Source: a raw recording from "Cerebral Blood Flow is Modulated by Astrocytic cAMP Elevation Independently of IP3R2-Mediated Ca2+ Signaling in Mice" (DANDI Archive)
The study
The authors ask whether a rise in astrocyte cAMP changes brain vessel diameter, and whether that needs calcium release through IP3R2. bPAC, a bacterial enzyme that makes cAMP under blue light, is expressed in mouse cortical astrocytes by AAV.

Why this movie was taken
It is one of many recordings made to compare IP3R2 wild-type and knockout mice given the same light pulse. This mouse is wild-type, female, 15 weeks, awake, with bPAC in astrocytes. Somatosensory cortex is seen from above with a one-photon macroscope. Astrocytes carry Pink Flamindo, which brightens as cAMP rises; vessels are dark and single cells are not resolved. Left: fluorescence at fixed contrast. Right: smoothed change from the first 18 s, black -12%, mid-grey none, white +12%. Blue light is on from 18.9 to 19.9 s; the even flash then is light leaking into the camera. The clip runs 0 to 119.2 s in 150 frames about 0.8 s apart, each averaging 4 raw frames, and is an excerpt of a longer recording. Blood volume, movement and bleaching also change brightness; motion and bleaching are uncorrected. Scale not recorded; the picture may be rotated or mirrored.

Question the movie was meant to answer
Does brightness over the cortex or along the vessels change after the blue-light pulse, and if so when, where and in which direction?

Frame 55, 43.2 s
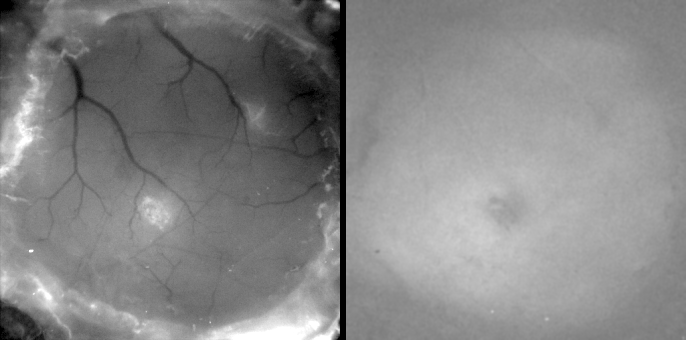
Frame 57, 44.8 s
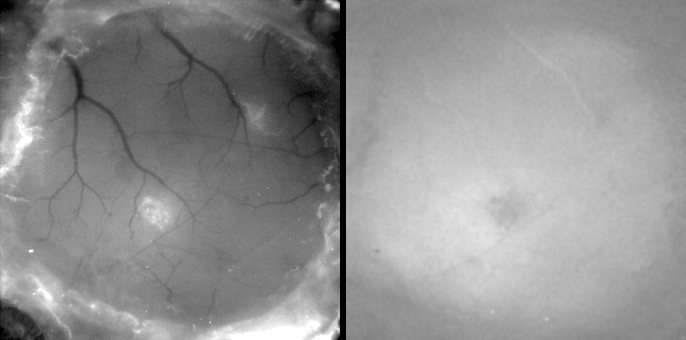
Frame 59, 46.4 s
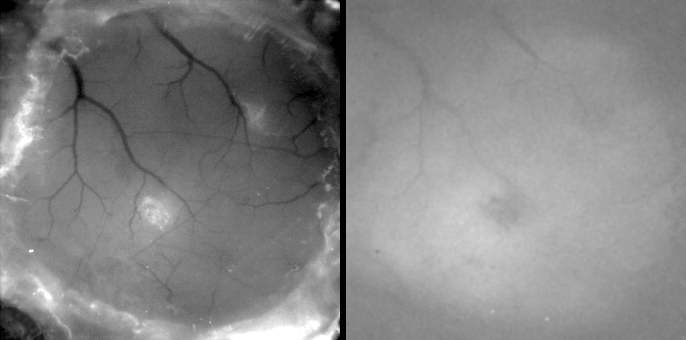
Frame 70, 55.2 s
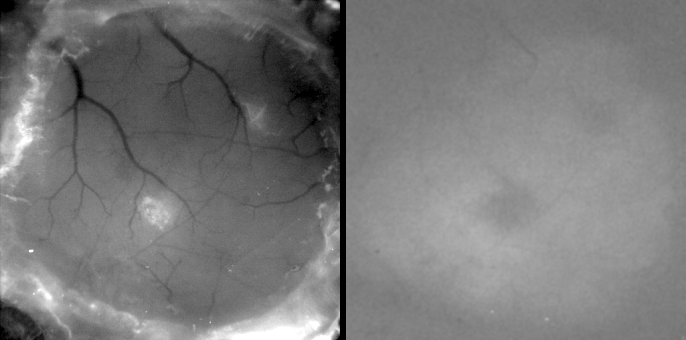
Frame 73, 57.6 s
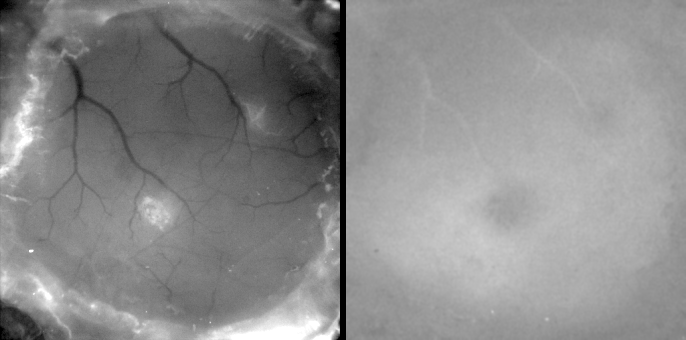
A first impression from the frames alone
A smooth zone of early signal loss grows outward from the large patch, distinct from the patch's own texture. From 20.8 to about 36.8 s the patch's lower percent signal is a small, textured spot matching the patch, as expected if bright background dilutes a normal response. By 43.2 to 46.4 s a smooth dim halo appears, first more on the side away from the nearer tree. By 55.2 to 74.4 s it is a diffuse disc clearly wider than the patch, and the fine texture has gone. Static dilution cannot make a growing zone. It could be cAMP clearance starting in the patch and moving outward, for example reactive astrocytes with more phosphodiesterase, or cAMP leaving through gap junctions. A local delayed rise in blood volume, local bleaching, or a radial gradient of expression or light that only looks like a front are also possible.

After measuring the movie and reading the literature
CAMP signal fades early around one bright patch
In both recordings of one mouse, the light-triggered astrocyte cAMP signal faded about 15-20% faster in a disc around a bright patch (probably a virus injection site) than in nearby cortex, but there is no firm evidence that this faster fading spread outward and no clear repeat in another mouse.

Tests that would decide the cause come first, because they are missing: there is no cAMP-insensitive protein, blood-volume channel, phosphodiesterase inhibitor or histology. What follows is a measured difference in fading, not measured clearance.

Around the large bright patch the signal declines faster. Early on the dark spot matches the textured patch, while tissue just outside is brighter than tissue further out. That order reverses: the 20-30 px ring passes below the 50-62 px ring at about 50 s and is clearly lower at 58-66 s. Baselines at similar radii are nearly equal, so constant background cannot explain it. The scaled deficit reaches about -1.2% near 58 s and is almost gone by 96 s, against 0.07% noise. The decline is faster than the surround in 4 of 4 sectors in 2 of 2 trials of this mouse, and survives changes of reference and baseline, though its size changes about twofold.

It does not clearly repeat elsewhere. The smaller patch agrees in 3 of 4 sectors; the fourth is opposite. In the knockout mouse the centre patch fails on two sides, and in the remaining wild-type the patch lies at the response edge. So this is one mouse, and the first reader's halo bias is a larger pattern: the right side of this cortex fades about 20 s later.

Outward growth is less secure. Half-radius rises from about 25 to 37 px, but early values rest on a very small deficit, the foot hardly moves, and one fixed profile carries 92.5-98% of the deficit variance. Letting each ring wait before speeding up does not improve the fit, although faint outer rings in trial 288 prefer a late start. Fixed-rate simulations widen less than the data. Slow spread is neither shown nor excluded.

The processing is unlikely to have made the disc: four-frame averaging and smoothing are the same everywhere, there was no clipping after 26 s, and the excerpt includes the whole decay. One-photon imaging sums depth and scatters light, so the disc's edge and true width are unknown.

The patch is probably an AAV injection site. Transgene load and injury cause local gliosis (PMC10944330; PMC3479098); bPAC expression is linked to astrogliosis (PMC8760681) and has dark activity (PMC8522238). Faster clearance, altered resting cAMP or sensor effects would look alike. Bleaching touches only the core. Capillary blood volume remains possible: visible vessels show no matching event, but the deficit grew 1.24-fold where the response grew 1.7-fold.

The source article could not be read. No paper found describes this; it is mainly a caution about kinetics near presumed injection sites.

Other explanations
1. Travelling clearance front or loss through gap junctions. For: half-radius rises; small-patch centre leads its rim; late fitted onset in outer rings of 288. Against: no fit gain from a delay, fixed foot, mostly one profile. About 0.12.

2. Local delayed blood-volume rise. For: the deficit grows only 1.24-fold (-1.16 to -1.44%) between trials whose response grows 1.7-fold, so it is not cleanly proportional to cAMP. Against: vessel-minus-parenchyma contrast at 22-42 px is about -0.4% from 22 to 58 s with no peak at 55-60 s and near 0 by 74 s. Capillary volume was not measured; no reference channel. About 0.18.

3. Regional gradient misread as a disc. For: large left-right gradient, small patch opposite in one sector, many low values at response edges. Against for the big patch: 4 of 4 sectors in 2 of 2 trials. About 0.06.

4. Bleaching or drift. For: patch core drifts faster before the pulse (-2.5 vs -1.9 %/min; -2.2 vs about -1 in 288) and in 288 ends about 1% low. Against: the halo recovers by 96 s. About 0.03.

5. Static dilution. Explains part of the small textured core; cannot make the crossing. About 0.01.

Sensor saturation, resting cAMP or pH (Pink Flamindo is pH-sensitive; PMC5544736) is inside the fixed-zone account and not separable from clearance here.

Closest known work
Nearest: PMC8760681 (opened, passages): bPAC in mouse hippocampal neurons causes chronic astrogliosis without light, attributed probably to dark activity. Same: bPAC changes tissue where expressed. Differs: neurons, no cAMP kinetics. Left as new: faster fading of the astrocyte cAMP signal around a patch, in one mouse.
PMC10944330 (opened, passages): AAV8 gliosis near cortical injection sites proportional to transgene expression. Differs: neuronal opsin, no cAMP.
PMC3479098 (opened, passages): needle stab gives astrogliosis about 400 um in extent at 6 days, with Cx43 changes. Differs: striatum, no cAMP; scale here unknown.
PMC8522238 (opened, passages): bPAC dark activity raises resting cAMP and PKA activity. Not spatial, not astrocytes.
PMC6981284 (opened, passages): Pink Flamindo in cortical astrocytes; responses vary between cells, baseline brightness does not predict amplitude. No decay map in passages read.
PMC5544736 (opened, passages): sensor properties and bPAC pairing in HeLa cells.
PMC12554215 (opened, keyword hits only): DdPAC in cortical astrocytes; no relevant passage found.

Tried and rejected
Full rings alone (confounded by the left-right gradient; replaced by sectors). Low peak as cause of early decay (no correlation elsewhere). Motion and repeated frames (none). Bleaching for the halo (recovers). Larger-vessel darkening timed to the deficit (none). Onset-delay model (no real gain). Blue-light hotspot: leak falls smoothly from about 1,140 to 800 units over 130 px, though it includes patch fluorescence and about 3% of pixels saturate. Display clipping: none here after 26 s; in 288, 3% of change-panel pixels clip at 26-30 s, which would understate peak and so lengthen, not shorten, the apparent decay of the bright ring. My first claim that the patch is simply the field minimum was narrowed: it depends on the mask.

